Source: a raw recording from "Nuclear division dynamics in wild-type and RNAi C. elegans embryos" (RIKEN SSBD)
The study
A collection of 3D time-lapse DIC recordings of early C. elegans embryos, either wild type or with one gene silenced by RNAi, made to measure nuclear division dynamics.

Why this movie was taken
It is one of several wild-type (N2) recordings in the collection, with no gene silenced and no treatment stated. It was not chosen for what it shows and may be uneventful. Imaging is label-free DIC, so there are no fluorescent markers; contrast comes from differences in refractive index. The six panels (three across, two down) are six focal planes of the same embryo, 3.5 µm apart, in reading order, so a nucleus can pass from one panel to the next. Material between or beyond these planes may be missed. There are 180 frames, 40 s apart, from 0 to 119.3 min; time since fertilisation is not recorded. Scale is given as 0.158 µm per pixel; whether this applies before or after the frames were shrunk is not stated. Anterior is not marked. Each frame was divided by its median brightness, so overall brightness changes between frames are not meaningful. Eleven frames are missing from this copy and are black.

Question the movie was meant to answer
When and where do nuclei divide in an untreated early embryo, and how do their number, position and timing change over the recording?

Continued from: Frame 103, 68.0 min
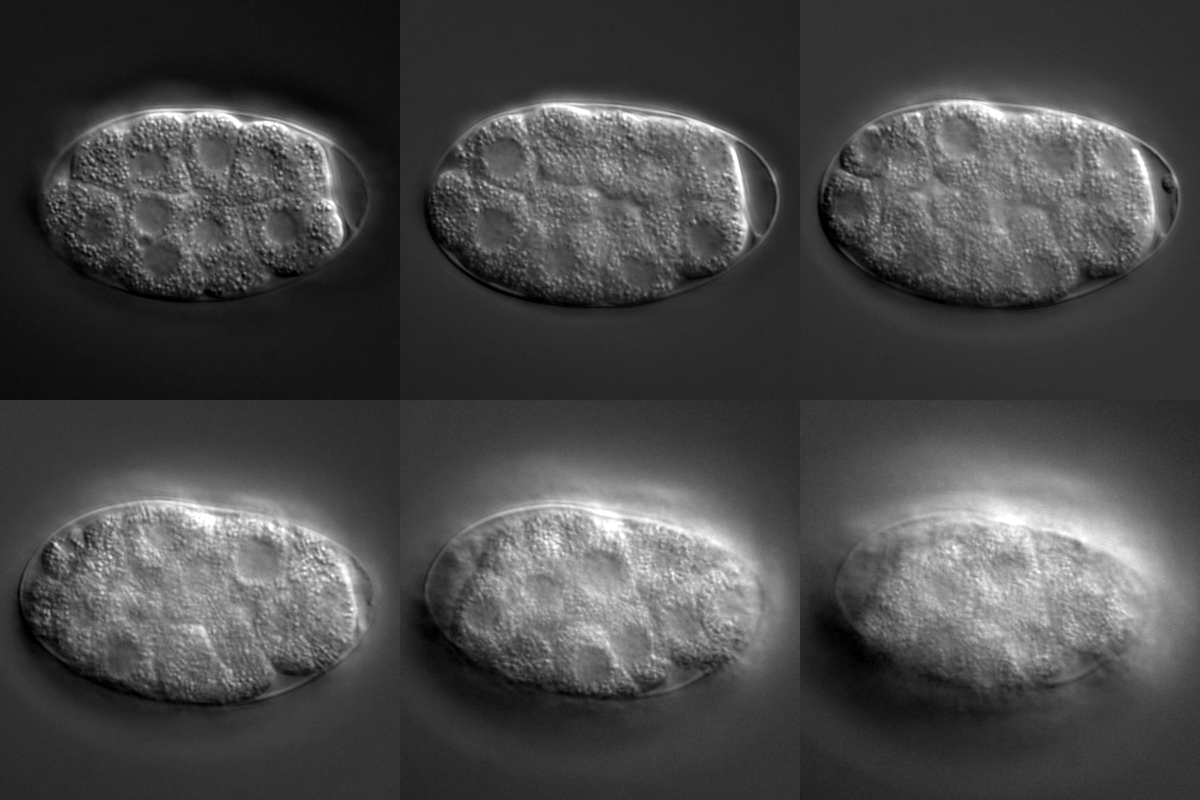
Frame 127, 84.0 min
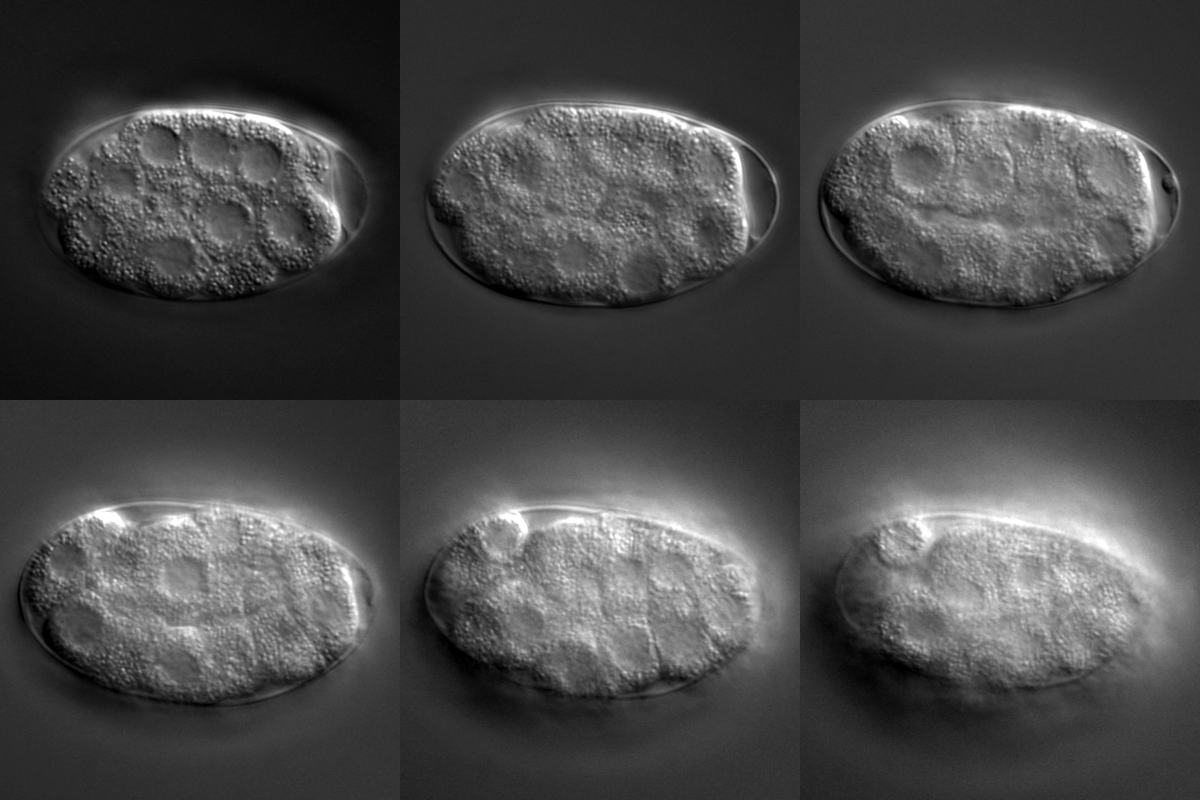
The roughly 24-cell embryo begins its next divisions with the MS and C daughters, while one gut precursor starts to sink inward. In the deep ventral planes MSp's nucleus loses its outline at about 69-71 min and MSa's at about 72 min, and new round nuclei stand near them by 74-75 min. That is about 20 min after MS's own breakdown. Ca and Cp, on the shallow face, follow at about 80-81 min, roughly 26 min after C; a small clear nucleus there at 84 min is probably a daughter. Ea, Ep and most AB cells keep large, round nuclei, so the embryo probably has about 28 cells. In other work, E's daughters are the first cells with a gap phase (PMC4309120), which fits Ea and Ep outlasting their MS cousins.

Ea's nucleus, just under the ventral surface at 68 min, moves about 6 µm toward the embryo's centre by 84 min, while neighbouring AB nuclei hold their places. This is probably the start of gastrulation, which begins with Ea and Ep at the 26-cell stage (PMC3583717). Ep shifts less, and apical constriction cannot be seen.

The cells also repack. The anterior-dorsal notch closes by about 76 min, while a gap opens under the posterior-ventral shell. There a small rounded cell, probably a P3 daughter, stands out in the deep planes by 84 min; a clear nucleus at its place argues against mitosis.

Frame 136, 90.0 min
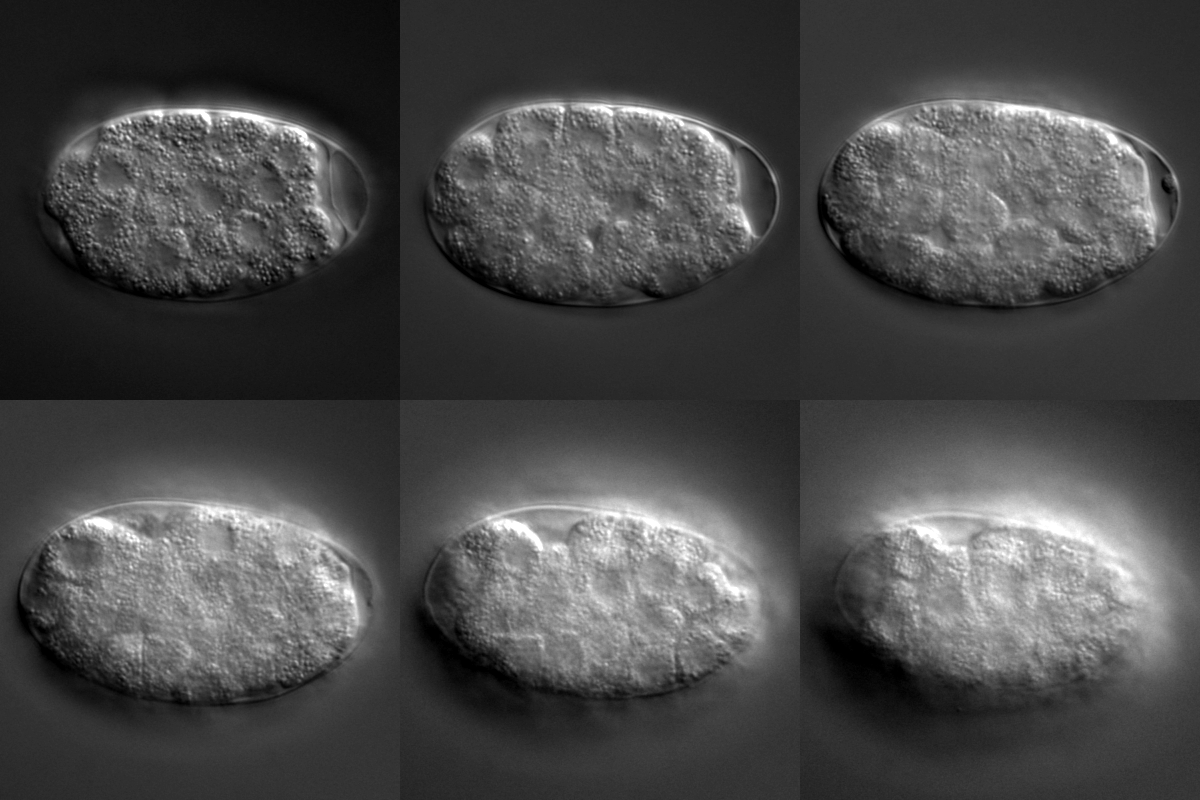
The AB lineage is passing through its next division round, from about 16 towards 32 cells, and the two E cells probably follow. Dorsal nuclei on the shallow face lose their outlines from about 85 min and the large, round ventral row by about 87 min, as expected if envelopes break down. Short boundaries then partition the ventral cells, and smaller, soft-edged clear areas at 90 min are probably re-forming daughter nuclei, so many sister pairs are mid-division. Some deeper cells still show nuclei. Breakdown comes roughly 25 min after the last AB round, against 16 min before, supporting a lengthening cycle.

Ea's nucleus reaches the embryo's middle by about 86 min, roughly 7 µm deeper than at 68 min, and then fades with Ep's at about 87-88 min. That is some 36 min after E's own breakdown, much longer than for the MS daughters. A large convex cell border near the centre then marks about the same place, so it is probably Ea rounding for division inside the embryo. Cells now lie between it and the ventral shell, which fits ingression.

The dorsal–ventral interface breaks up as rounding and dividing cells repack. The posterior-ventral rounded cell now extends shallower, and the gap beside it deepens into a cleft, probably as dividing neighbours round and pull away.

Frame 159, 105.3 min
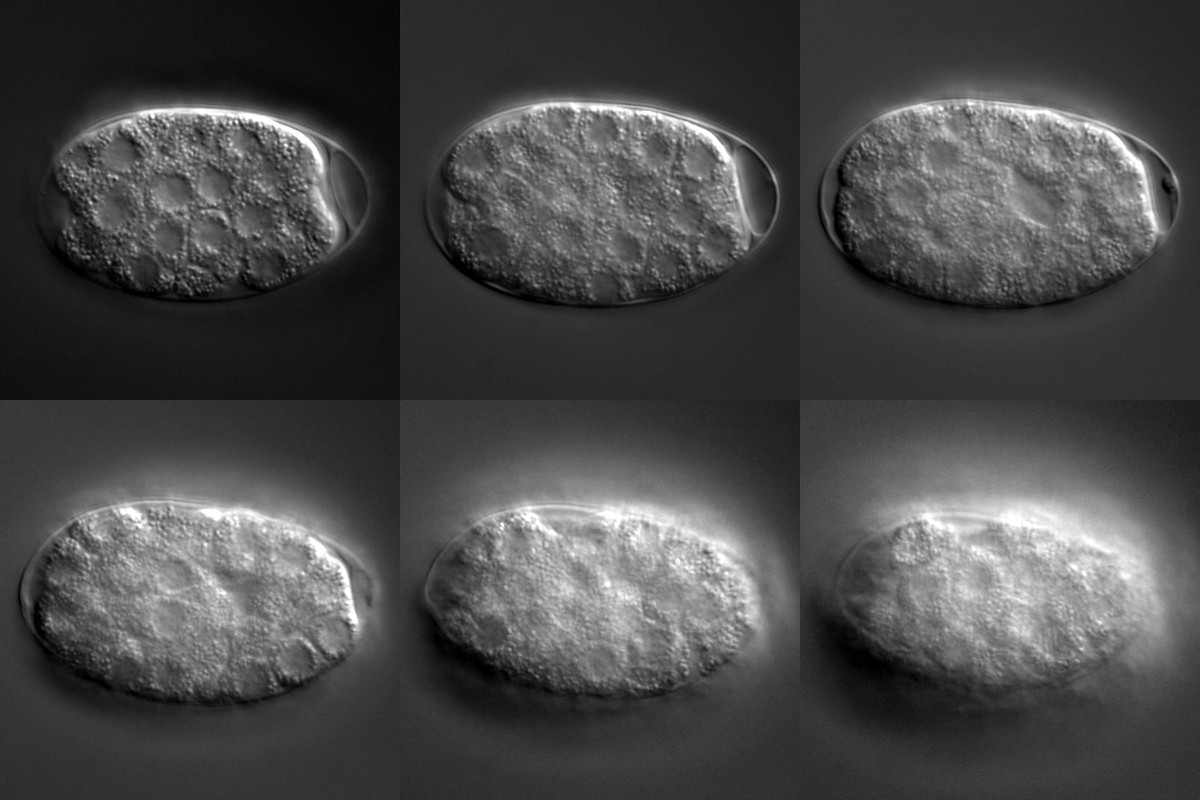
The embryo has largely completed the staggered division round, and its shallow-face cells are back in interphase with more, smaller nuclei. The soft-edged areas at 90 min resolve into round nuclei by about 95–97 min. By 105.3 min they are sharply outlined and closely packed across the two shallowest planes, as expected when envelopes re-form and imported material swells them. This supports a mostly completed AB16-to-AB32 round, probably bringing the embryo to 40–50 cells, although the deep planes are too blurred for an exact count.

Repacking follows division. Rounded cells still flank the posterior-ventral cleft at 97.3 min, then flatten; by 102.6–105.3 min only a shallow space remains, consistent with falling mitotic tension and renewed adhesion.

Clear areas lie centrally in the third and fourth planes, surrounded by other cells. They occupy the region into which Ea's nucleus had moved before it faded, so they are probably internalised E descendants, although the sisters cannot be assigned one by one. An elongated one could be a spindle or an obliquely viewed nucleus.

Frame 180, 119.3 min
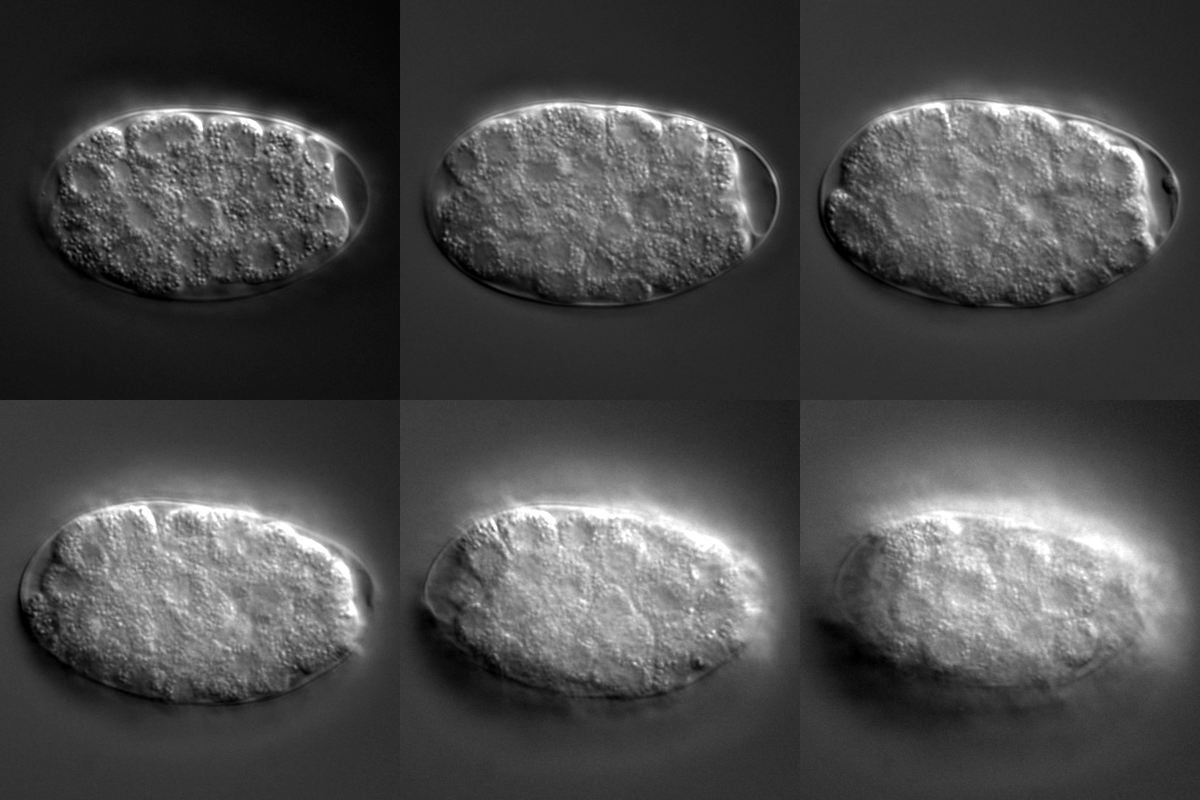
The embryo leaves interphase and begins another staggered division round, probably AB32 to AB64, which is unfinished when the recording ends. Shallow nuclei stay round to 108 min, but by 112 min several central and dorsal ones have lost their outlines and granules lie in streaks, consistent with envelope breakdown and spindles. Most losses fall between about 110 and 114 min. Smaller round nuclei near the anterior end at 114.6–119.3 min are probably re-formed daughters. The interval since the last AB breakdown is about 25–26 min, nearly the same as the one before, so the AB cycle does not lengthen clearly here, although different cells may be compared.

Ventral cells lag: they keep clear nuclei through 114.6 min, then by 119.3 min bulge against the shell with clefts between them, probably rounding as they enter mitosis. A small cell also protrudes into the anterior gap.

Two nuclei nearer the centre, in the second to fourth planes, stay clear to about 117–119 min while most shallow cells divide. This fits slow-cycling E descendants inside the embryo, though neither lineage is proven. A large polygonal cell also stands out deep in the fifth plane, but it cannot be identified. A final cell count is not reliable.

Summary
The embryo divides a large zygote into smaller cells inside a rigid shell, using lineage-specific clocks and spindle directions. Its two pronuclei were joined at 0 min, had centred by 2 min, and lost their envelopes around 2.7 min. An off-centre furrow made AB and P1 at 5.3–8 min. AB entered mitosis first (about 16–17 min), P1 followed (18.7 min), and four cells were present soon after 21.3 min. ABa and ABp divided with a skew in depth (30–32 min), followed by EMS (about 35 min) and P2 (38–40 min), giving about eight cells. The cells then rolled around the long axis while in interphase.

Four AB daughters divided at 44.7–50 min, then MS and E (50–54 min), C (55–58 min), and the next AB round with P3 (about 61–66 min), giving roughly 24 cells. The MS daughters followed at about 69–75 min and the C daughters at about 80 min. Meanwhile Ea's nucleus sank from the ventral surface to the embryo's middle, probably the start of gastrulation. The next AB round came at 85–90 min, with the E daughters at about 88 min, and another AB round began at about 110 min. Cells repeatedly rounded, opened clefts, then flattened together, probably as mitotic tension rose and fell.

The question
The movie answers this partly: well to about 75 min, then less and less clearly. Nuclei rose from two joined pronuclei (0 min) to two in separate cells (8–12 min), four (26.7 min), about eight (42 min) and probably fifteen (59.3 min). After that, the estimates are about 24 (68 min), about 28 (84 min) and 40–50 (105.3 min), with no reliable final count. AB cells led every early round, starting toward the anterior and dorsal sides; EMS, C and P cells followed posteriorly and ventrally. AB breakdown intervals were roughly 14, 15, 16, 25 and 26 min, so the cycle lengthened most after the 24-cell stage and then stayed nearly level. The MS, C and E daughters took about 20, 26 and 36 min. Blurred deep planes, missing frames and untraceable sisters limit the later record.

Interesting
1. The cells rolled around the long axis at about 41–44 min, then swung back from 46 min as AB cells elongated. This could be mechanical settling, or chiral cortical forces twisting the whole embryo. The movement is fairly certain, but whether the shell turned is not. Beads on the shell plus labelled nuclei would separate these, and reducing cortical flow would test the cause.

2. The lag between lineages grew: about two minutes between AB and P1, about three between EMS and P2, then P3 broke down around 62 min, some eight minutes after its sister C. Unequal cell size or regulators such as PLK-1 could compound over divisions. I am fairly confident of the trend, less of exact intervals. Histone imaging in *par* mutants that equalise daughters would test it.

3. Ea's nucleus moved about 7 µm inward between 68 and 86 min while neighbouring AB nuclei stayed in place, and it outlasted the MS daughters' nuclei by about 16 min. A pause in the cell cycle may give Ea time to ingress before it divides. The movement is fairly certain, the name Ea probable, the causal link a guess. In another wild-type recording a nucleus with a similar lifespan also sank by about 8 µm. Membrane and *end-1* reporters would confirm identity, and forcing early E division would test the link.

